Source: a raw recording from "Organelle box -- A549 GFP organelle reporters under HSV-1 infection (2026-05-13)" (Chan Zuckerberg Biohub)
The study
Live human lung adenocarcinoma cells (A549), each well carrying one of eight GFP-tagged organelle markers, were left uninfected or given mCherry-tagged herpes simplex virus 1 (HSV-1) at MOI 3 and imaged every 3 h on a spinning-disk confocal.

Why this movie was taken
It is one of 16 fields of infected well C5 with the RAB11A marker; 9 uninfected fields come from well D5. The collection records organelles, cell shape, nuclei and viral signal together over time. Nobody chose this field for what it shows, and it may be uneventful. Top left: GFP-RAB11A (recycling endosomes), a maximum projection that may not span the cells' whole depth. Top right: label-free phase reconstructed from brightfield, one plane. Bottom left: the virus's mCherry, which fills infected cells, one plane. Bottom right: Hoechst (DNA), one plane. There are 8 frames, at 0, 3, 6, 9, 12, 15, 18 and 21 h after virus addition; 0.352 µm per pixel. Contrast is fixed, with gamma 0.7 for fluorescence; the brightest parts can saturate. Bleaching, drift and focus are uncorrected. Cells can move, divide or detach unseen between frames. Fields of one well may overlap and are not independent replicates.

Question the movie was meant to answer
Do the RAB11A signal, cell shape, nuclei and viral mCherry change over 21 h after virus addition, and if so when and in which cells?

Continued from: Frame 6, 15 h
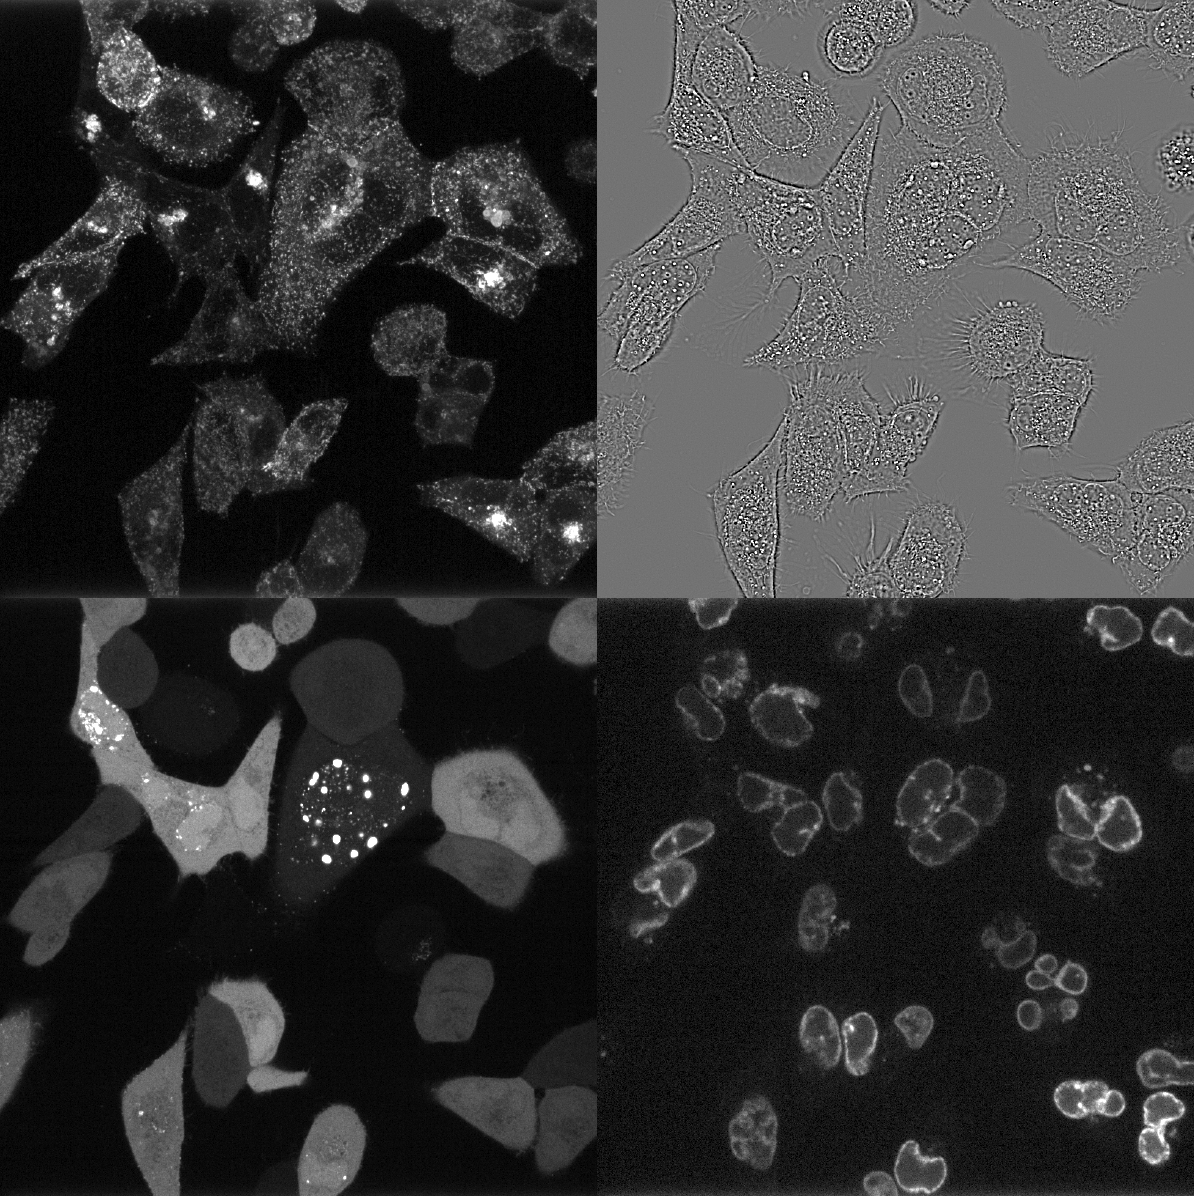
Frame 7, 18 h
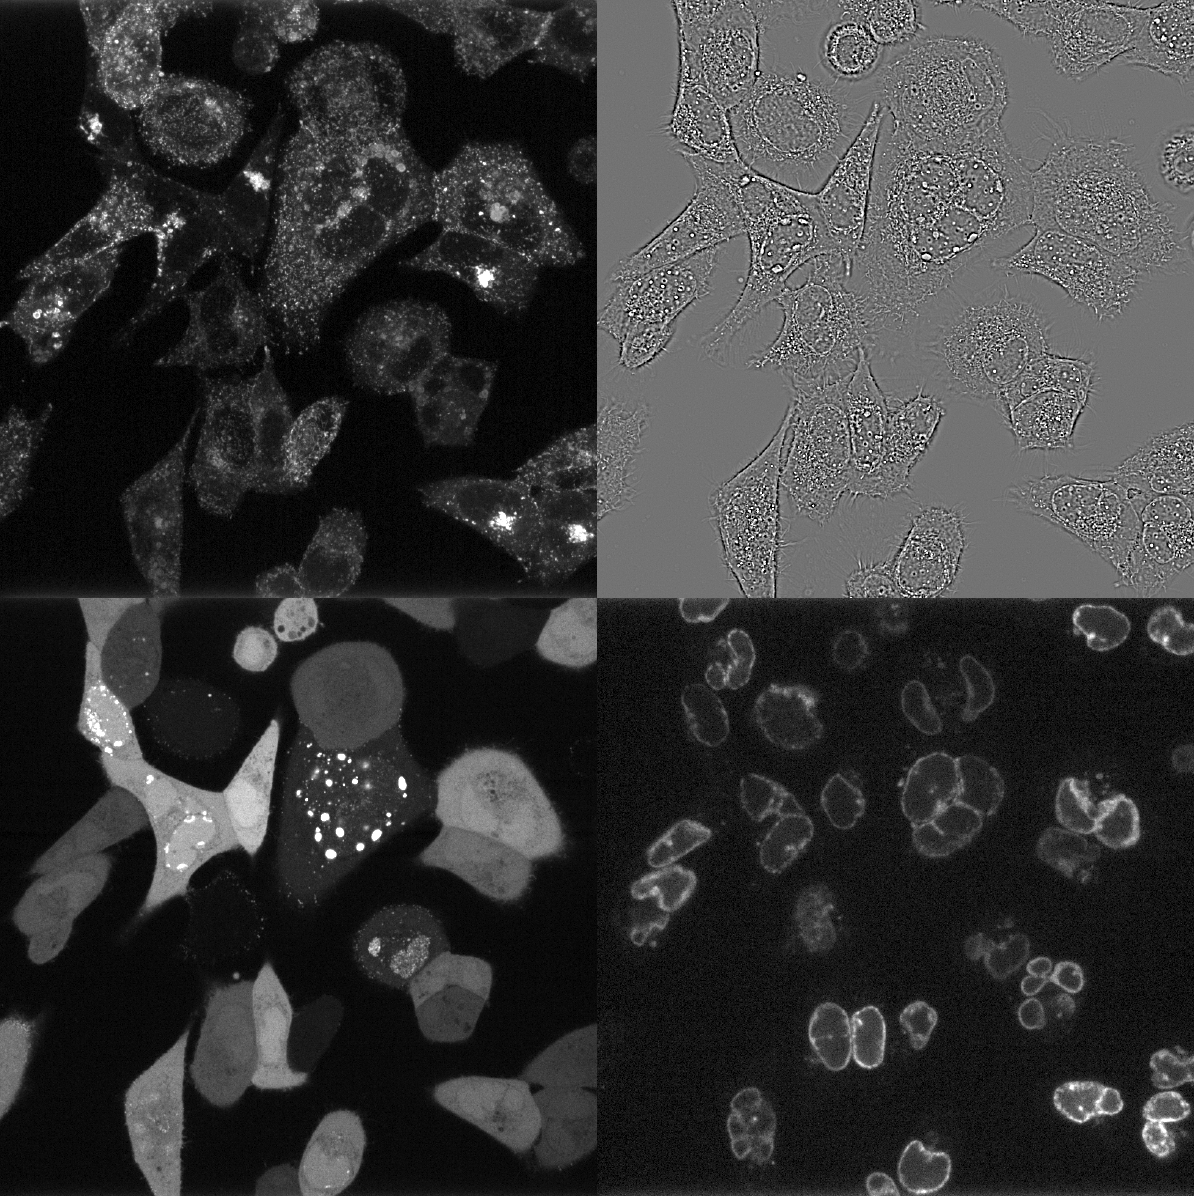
Infection is still recruiting new cells, and their reporter does not all behave alike. The round cell attached to the small lower-right pair, with only a few nuclear specks at 15 h, now has dense granular mCherry over both a large and a small nuclear lobe and weak, speckled cytoplasm. It resembles the central syncytium at 9 h, which supports viral protein gathering first at nuclear sites, though aggregates remain possible. It has also lost its fringe of retraction fibres and spread. Two dim cells, beside and below the left network, are now ringed by mCherry puncta at their margins, perhaps attached or newly exported virus.

Neighbouring cells keep separate cytoplasm: the small pair now differs sharply across its border, its upper half having overtaken the lower, and the left spindle cell is brighter than the cell it touches. Each therefore seems to build up reporter at its own rate.

That neighbour's RAB11A cluster has broken into a looser trail while its perinuclear mCherry foci enlarge; other cells keep compact clusters. One rounded cell has gained mCherry-excluding vacuoles, suggesting damage. Hoechst rims persist, and most cells remain attached.

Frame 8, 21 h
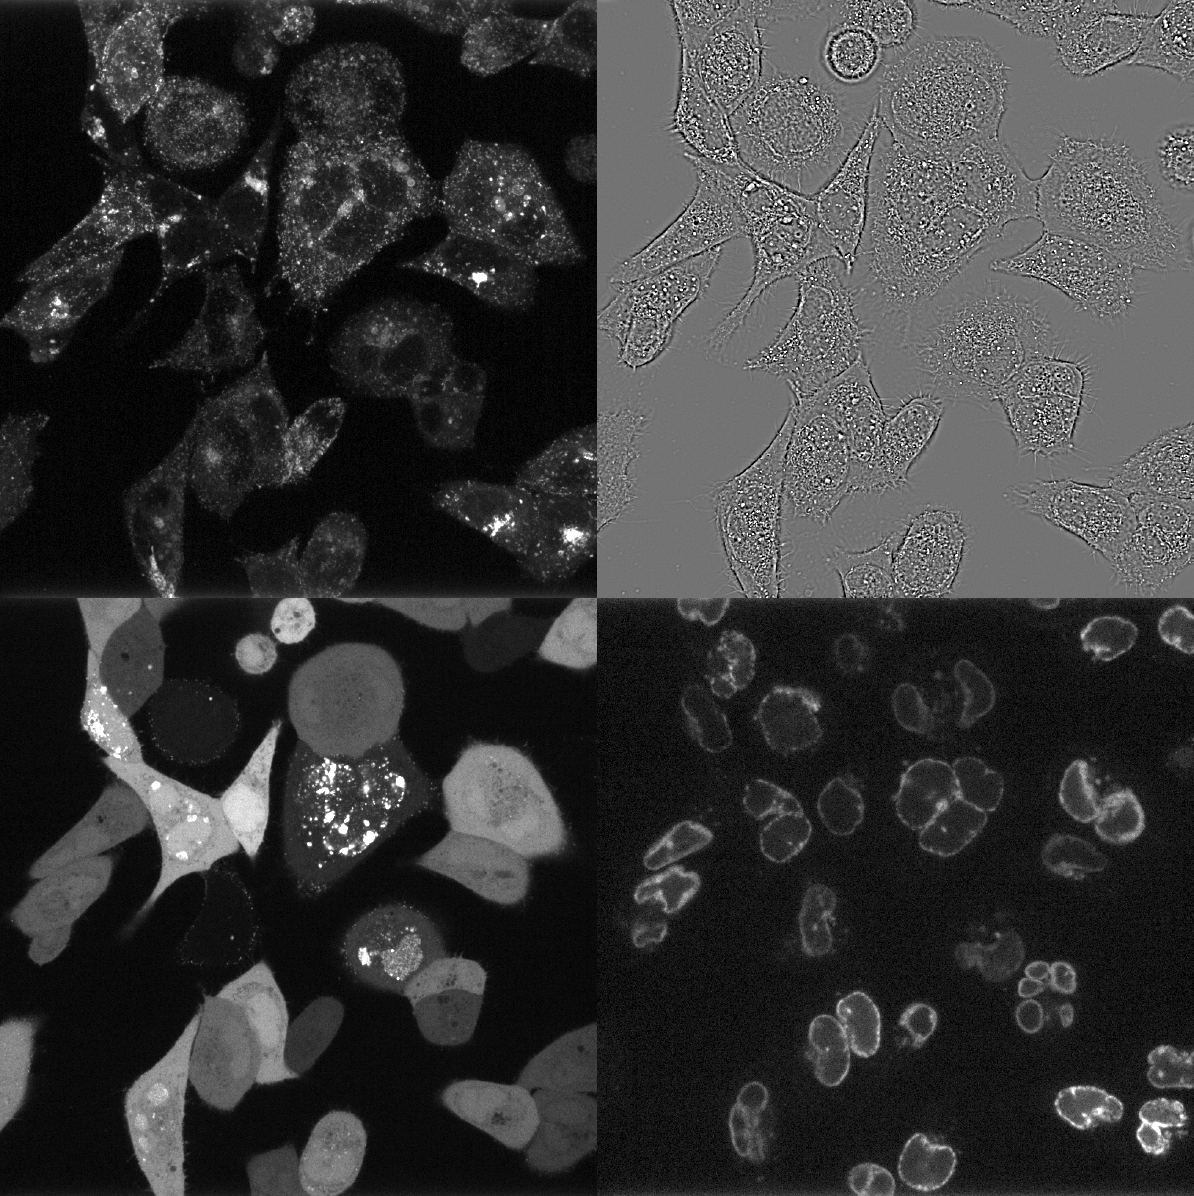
Infection has reached a late stage in which viral protein is being rearranged more than newly switched on. In the central syncytium, the large rounded mCherry foci of 18 h, many of them against the nuclear rim, have given way to more numerous, irregular clumps spread through the nuclear interiors, and the dense bodies that matched the foci in the label-free image have faded. The foci have probably broken up within the nuclei, though a different optical slice could contribute. In the later-responding round cell, the brightest clump lies at the smaller nuclear lobe and cytoplasmic specks increase, so it lags the syncytium.

Two nearly dark cells, beside and below the left network, stay ringed by about as many mCherry puncta as at 18 h, without a matching cytoplasmic rise. Attached virus from neighbours would explain this, but internal assembly is possible.

RAB11A in the syncytium has tightened into a bar between the nuclei, while the bright right-hand cell's large RAB11A bodies have mostly become smaller puncta, so neither change was one-way. The rounded cell's vacuoles have also diminished, weakening the case for damage. Hoechst rims persist, and most infected cells remain attached, with no widespread lysis by 21 h.

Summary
RAB11A recycling endosomes normally gather beside the nucleus and send membrane back to the surface. At 0 h these A549 cells show that layout, with scattered puncta and no mCherry. By 6 h many cells have contracted onto retraction fibres, and about five show faint viral reporter. By 9 h expression is widespread but uneven, and three neighbours have apparently fused into a syncytium with its nuclei drawn together. From 9 to 21 h many nuclei show Hoechst rims around cleared interiors, consistent with replication compartments displacing chromatin. Contraction stops by 9–12 h, with about half the field covered and some cells flattening, while mCherry keeps rising and reaches later responders. RAB11A clusters become compact and bright in several cells by 12–15 h, then some loosen or fragment by 21 h; the syncytium's endosomes disperse, cluster, form an arc and tighten between its nuclei. Its nuclear mCherry foci enlarge, then become irregular clumps. Most infected cells remain attached at 21 h. Infection therefore proceeds asynchronously, without widespread lysis.

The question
Yes, all four features change. Viral mCherry appears first at 6 h in a few cells and fills about 38% of the cell area at 9 h, 70% at 12 h and 94% at 21 h. Clear nuclear rims rise from none at 0–3 h to about 25–40% of nuclei at 9–18 h, against 0–3% in uninfected fields, and occur in dim cells too. Cell cover falls from 73% to 59% by 6 h, largely in cells without visible mCherry, and to 52% by 9 h; uninfected cells instead spread to fill their fields. RAB11A changes differ between cells, but overall the signal concentrates: the brightest 1% of cell area holds about 5% of it at 0 h and 8% at 21 h, while uninfected fields stay at 4–5%. Its mean falls about 38%, against 26–30% without virus, so bleaching may explain only part. Two other fields of the infected well behave alike, so these changes go with infection, though one well per condition, focus and 3 h gaps limit the proof. In other work, endosomes gather beside the nucleus and later spread again as HSV-1 infection advances (PMC7948757).

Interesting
1. mCherry takes two forms: diffuse in most cells, but mainly focal inside nuclei in the syncytium (9–21 h) and a later cell (15–21 h); some cells show both. This could mean nuclear assembly sites, aggregates or a variant reporter virus. Some fluorescent tags on the capsid protein VP26 aggregate in nuclei (PMC3432071), but the tagged protein here is not stated. The difference is clear, its cause uncertain. Co-staining for capsid protein and ICP8, plus sequencing plaque-purified virus, would test it.

2. A nearly dark cell beside the left network has a cleared, Hoechst-rimmed nucleus by 12 h and gathers peripheral mCherry puncta from 15 h, ringed by 18 h. It may be productively infected with little soluble reporter, so low mCherry need not mean uninfected. Moderate confidence; viral-protein staining and viral-DNA FISH could confirm infection, and surface-capsid staining before permeabilisation could place the puncta.

3. The syncytium's nuclei come together by 9 h, before its RAB11A regathers between them at 12 h and then repeatedly reorganises. Fused cells may pool centrosomes and endosome traffic. Fusion is likely, pooling speculative. Faster imaging with centrosome and membrane markers, with dynein inhibition and gB blockade tested separately, would separate these steps.

